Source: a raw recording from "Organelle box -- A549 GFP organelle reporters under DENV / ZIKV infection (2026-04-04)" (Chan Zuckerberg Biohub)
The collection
Live A549 human lung adenocarcinoma cells, each well carrying one GFP-tagged organelle marker (seven markers in all), were imaged in 3D on a spinning-disk confocal as uninfected, Dengue-infected or Zika-infected wells, so that organelles and cell shape can be compared over time. This marker has one well per condition; fields of one well may overlap and are not independent replicates.

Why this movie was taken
It is one of nine fields of the Zika-infected well A6, not chosen for what it shows. Left panel: GFP-tagged PNPLA2, a marker for lipid droplets, as a maximum projection that may not span the whole cell depth; gamma 0.7, fixed contrast, the brightest parts can saturate. Right panel: label-free phase of the same field, one plane. 0.352 µm per pixel. Five frames, at 0, 6, 12, 18 and 24 h after the first; filming began a few hours after virus was added (exact delay and dose not given). No channel reports which cells are infected. Cells can move, divide or detach unseen between frames. Bleaching, drift and focus are not corrected.

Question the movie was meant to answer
In a Zika-exposed well, do the PNPLA2 signal and the number, shape and texture of the cells change over 24 h, and if so, when and in which cells?

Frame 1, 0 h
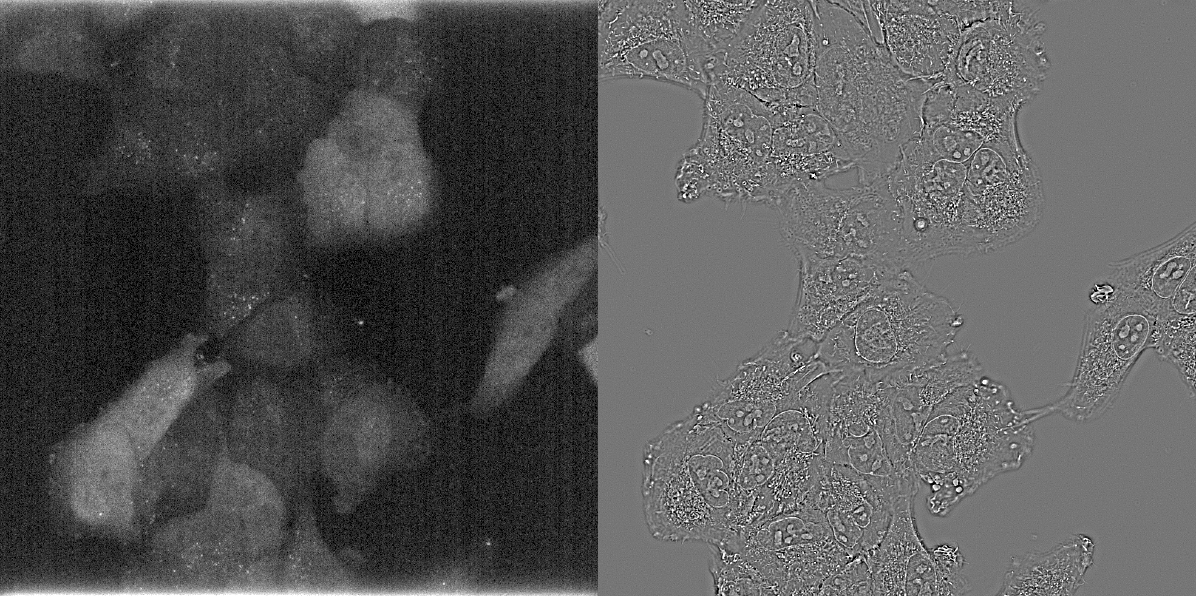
PNPLA2 (adipose triglyceride lipase, ATGL) is the enzyme that begins triglyceride breakdown at the lipid droplet surface, releasing fatty acids for mitochondrial oxidation or membrane synthesis. In other work, it moves between a diffuse or ER-associated pool and droplets, under the control of partners such as the activator ABHD5 and the inhibitor G0S2. Zika virus replicates on remodelled ER, the organelle from which droplets arise, and flaviviruses are known to draw on host lipid stores, so the experiment asks whether infection shifts this lipase or the droplets, and whether the cells survive.

Here, most PNPLA2 is diffuse, with only sparse small puncta, clearest in a dim cell in the middle of the island, where they cluster near its border with a neighbour. These are probably lipase-coated droplets, suggesting a small droplet store or little lipase recruited to it. Diffuse signal differs severalfold between neighbours, likely reflecting uneven expression of the tagged protein or cell thickness rather than infection.

The A549 cells are mostly flat, adherent and joined in epithelial islands, with intact nuclei, distinct nucleoli and granular cytoplasm; a few margins carry small blebs or vesicle clusters. No widespread cytopathic effect is evident, but early infection could look identical.

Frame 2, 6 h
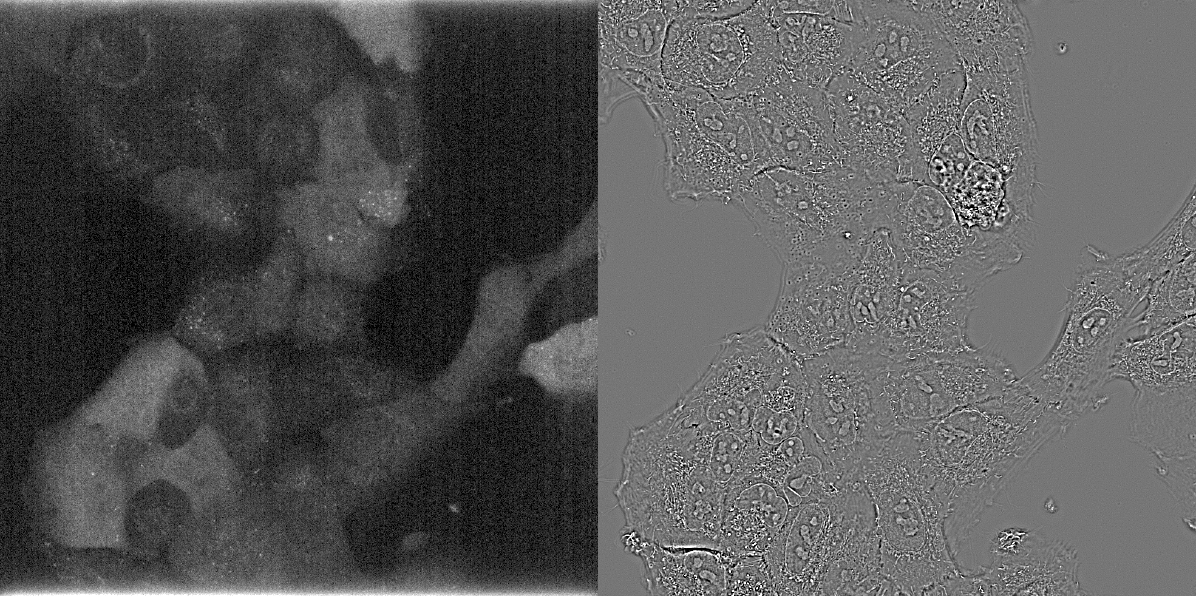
Most of the A549 cells are spreading and migrating as a healthy epithelium would. The blebby margins noted at 0 h have largely given way to thin, smooth lamellae, so those blebs were probably transient rather than early cytopathic effect. The lower island now meets the neighbouring cell group across a broad bridge instead of a thin process, and nuclei and nucleoli look intact.

The exception is one cell, or a large remnant of one, at the free edge of the upper island. It has become compact and densely vesicular, with PNPLA2 puncta crowded inside it. Retained diffuse PNPLA2 argues against complete membrane rupture. It is probably stressed or dying, but Zika cannot be separated from sporadic death here, and compaction alone could crowd existing droplets together.

Elsewhere PNPLA2 remains mainly diffuse with sparse puncta, giving no clear sign of population-wide lipase recruitment. The bright upper pair seen earlier has given way to dimmer cells there, possibly through thinning, rearrangement or bleaching.

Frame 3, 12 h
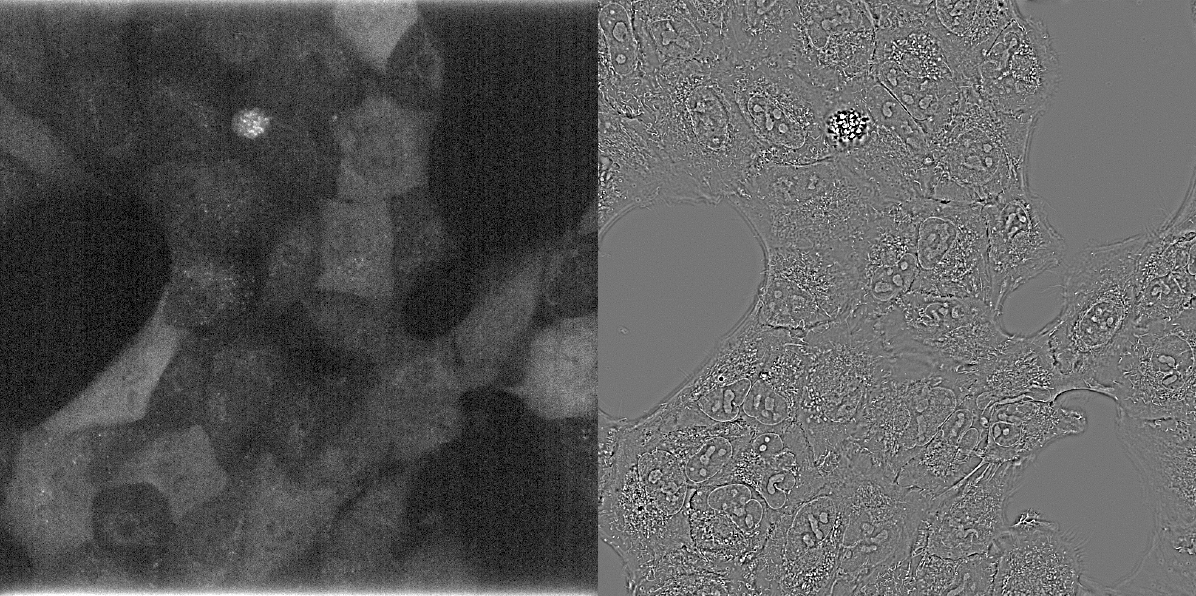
The A549 cells are still behaving mainly as a spreading, cohesive epithelium. They have closed much of the open space, and the main island now joins the neighbouring group through a broad sheet that encloses a small cell-free gap. The larger gap on the opposite side has a smooth concave rim, along which a PNPLA2-bright cell has elongated, probably stretched by tension at the free edge. Most nuclei and nucleoli look intact, so there is no widespread cytopathic effect.

The vesicular cell seen at 6 h is gone from its site. A round, densely granular body, roughly 11 µm across, now sits over the upper island with intense, clumped PNPLA2 signal. It is probably a dying cell or remnant, either the earlier one displaced or a new one. Shrinkage, rounding or autofluorescence could explain its brightness without lipase recruitment, and its infection status is unknown.

In attached cells PNPLA2 stays mostly diffuse. Puncta persist in the mid-island cell, now scattered around its nucleus, but are less evident in the upper island, possibly through droplet loss, spreading, focus or bleaching.

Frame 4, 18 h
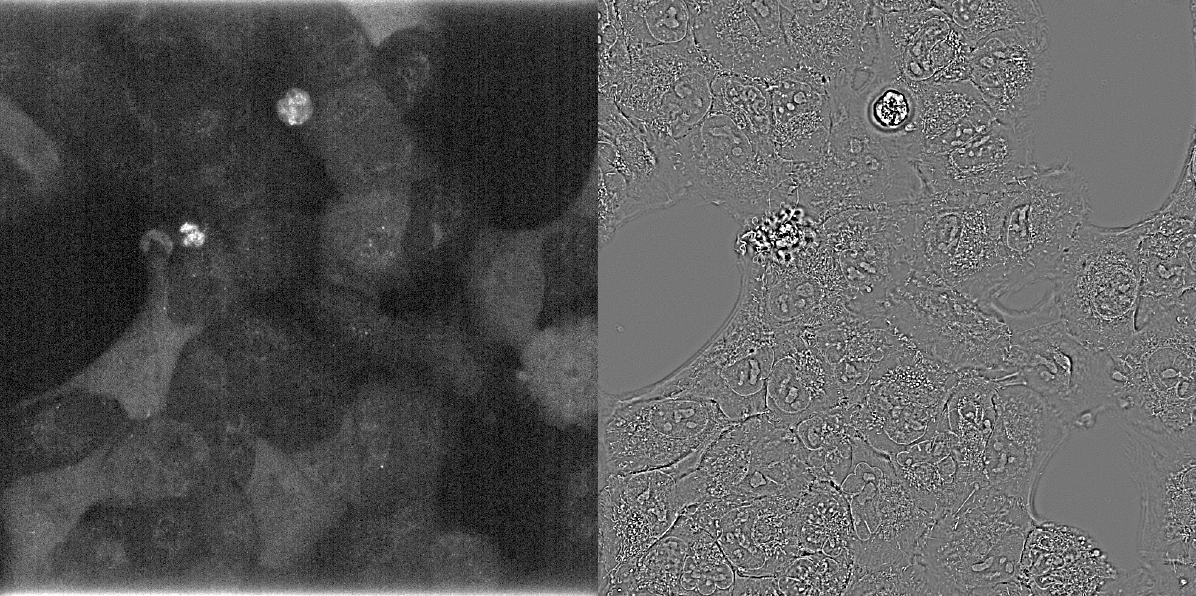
Cell death is becoming more visible, but it stays focal within a sheet that is still spreading. A blebbed, fragmented A549 cell or remnant now lies on the rim of the large gap, probably apoptotic. The compact round body over the upper island persists about 16 µm from its earlier position, or has been replaced by a similar one. PNPLA2 is intense in only part of the new cluster, as expected if lipase-coated membrane collapsed or autofluorescent debris condensed there; this need not mean active lipolysis.

The PNPLA2-bright rim cell has extended a narrow process alongside the cluster, ending in a folded, curved cap about 11 µm across. The cap is probably a membrane ruffle: uninfected cells make the same labelled crescents at free edges with no debris nearby. Engulfment of the debris is possible but is not shown.

At the lower gap, another cell is compact and densely granular yet PNPLA2-dim, so granularity alone does not brighten the signal. Elsewhere nuclei look intact, and the small gap has nearly closed. Diffuse PNPLA2 has dimmed in many attached cells, by about a quarter in one bright cell followed across the interval, and mid-island puncta are sparser. Bright cells in the uninfected well, imaged the same way, did not dim comparably over this interval, so bleaching alone is a weak explanation; thinning, focus or less tagged protein remain. Infection cannot be assigned.

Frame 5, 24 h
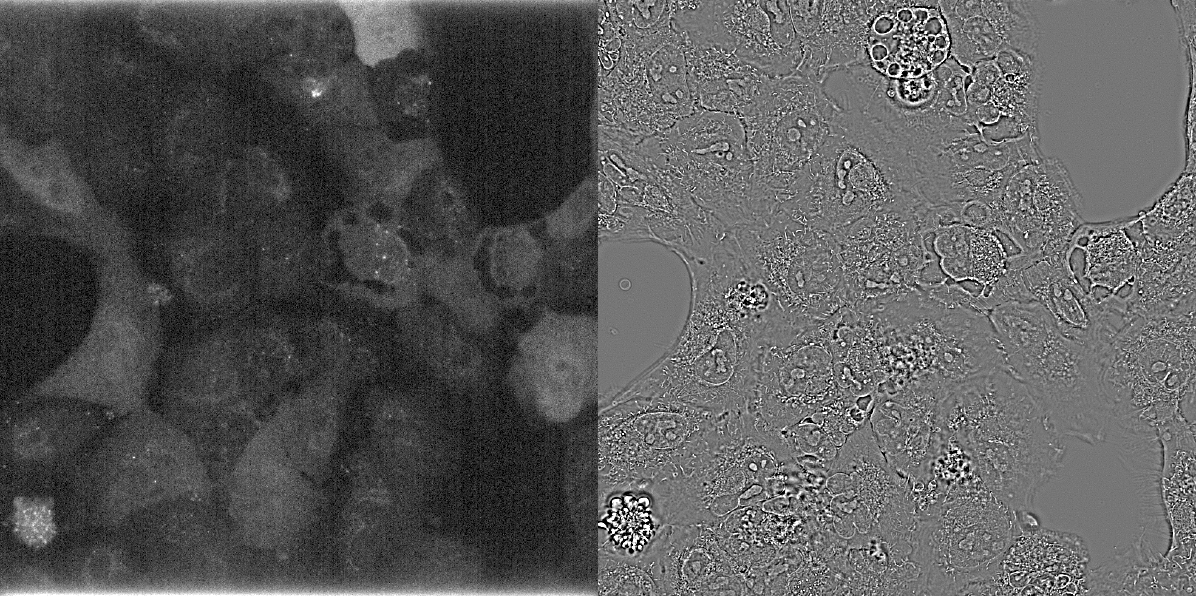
Cytopathic change now reaches several separate cells, the clearest shift so far. One A549 cell in the upper island has rounded to nearly 30 µm across and filled with large vacuoles. At three other sites, two on PNPLA2-positive bodies and one in a dimmer cell at the upper free edge, smooth-edged voids that exclude most of the marker partly surround a granular cell body. Around the two brighter bodies a thin labelled rim lies outside the voids; the cells at these sites were flat and void-free at 18 h. In other work, Zika drives ER-derived vacuolation and paraptosis-like death [PMC6971992], and A549 cells begin to round about a day after infection [PMC9431523]. Similar void-ringed cells stand in another field of this well at 24 h but in none of three uninfected fields, so infection is a plausible cause. Retraction gaps or one cell enclosing another could still explain the rings, and no marker identifies infected cells.

Coarse vesicle clusters have also appeared across the lower sheet. PNPLA2 over them is no brighter than around them, so they are probably not lipase-coated droplets. A newly rounded cell is densely granular and PNPLA2-bright, probably through compaction.

The rim cell has broadened along the large gap and its curved cap is gone. A smaller, dimmer cluster lies against it, about 25 µm from the earlier debris; it could be the residue of that debris or a new fragment, and uptake was not seen. Across the attached cells puncta recover to about their 6 h number, so the drop at 12 and 18 h was not a lasting loss. Most PNPLA2 stays diffuse and most nuclei intact.

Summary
PNPLA2 (ATGL) starts triglyceride breakdown at lipid droplets and supplies fatty acids that a flavivirus might exploit. Throughout the movie most tagged lipase stayed diffuse, with sparse puncta that are probably droplet-bound; in hepatoma cells, too, tagged ATGL is mostly cytoplasmic with some on droplets [PMC7316345]. Its level varied severalfold between neighbouring A549 cells.

From 0 to 12 h the cells mainly behaved as a healthy epithelium: early marginal blebs gave way to smooth lamellae, and separate islands joined into a sheet. One compact, vesicular cell or remnant at 6 h and a PNPLA2-bright granular body at 12 h were focal exceptions. At 18 h a fragmented cell lay on the rim of the large gap, while another cell elsewhere had become densely granular yet PNPLA2-dim. By 24 h abnormalities were more widespread: one rounded cell was full of large vacuoles, three cell bodies were bordered by marker-poor voids, and coarse vesicle clusters had appeared in the lower sheet. Most cells nevertheless remained attached with intact nuclei.

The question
The movie answers this partly. Shape and texture change focally from 6 h, and in several separate cells at 24 h. Cell coverage rises from about 60 to 88% of the field; three uninfected fields also fill in, to 87-100%, so spreading is not visibly blocked. Migration and division cannot be separated, and no net loss is evident. PNPLA2 becomes intense mainly in compact cells or debris (12, 18 and 24 h), where condensation or autofluorescence could explain it. Puncta in attached cells fall by about half at 12 and 18 h and recover by 24 h, with no net gain. Bright attached cells dim gradually, whereas the three uninfected fields end no dimmer than they began, so bleaching alone is a weak explanation; thinning, focus or loss of tagged protein remain. Void-ringed cells recur in a second Zika field at 24 h, and none of the three uninfected fields shows ringed or heavily vacuolated cells or coarse clusters then. This favours an infection effect between 18 and 24 h, but with one well per condition and no infection marker it cannot be assigned to particular cells.

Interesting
First, the marker-poor voids around three cell bodies at 24 h could reflect ER vacuolation, retraction or one cell enclosing another. The voids are clear and recur in another Zika field, but their origin is uncertain. Membrane and ER labels in 3D, with Zika envelope staining and frequent imaging, would distinguish these.

Second, the heavily vacuolated cell at 24 h is only modestly PNPLA2-positive, while a smaller round body against it has an intense focus. Its large vacuoles are therefore probably not lipase-coated droplets, and the body could be the earlier round remnant, being cleared or simply adhering. I am moderately confident of the first point and unsure of the second. Neutral-lipid, ER and lysosomal dyes would test both.

Third, the rim cell's curved cap beside debris at 18 h looks like efferocytosis, but uninfected cells form the same crescent ruffles at free edges without debris. A smaller cluster against the rim cell at 24 h may not be the same debris. Clearance is therefore a weak guess. Minute-scale imaging with a pH-sensitive debris label, with and without phosphatidylserine blocking, would test it.

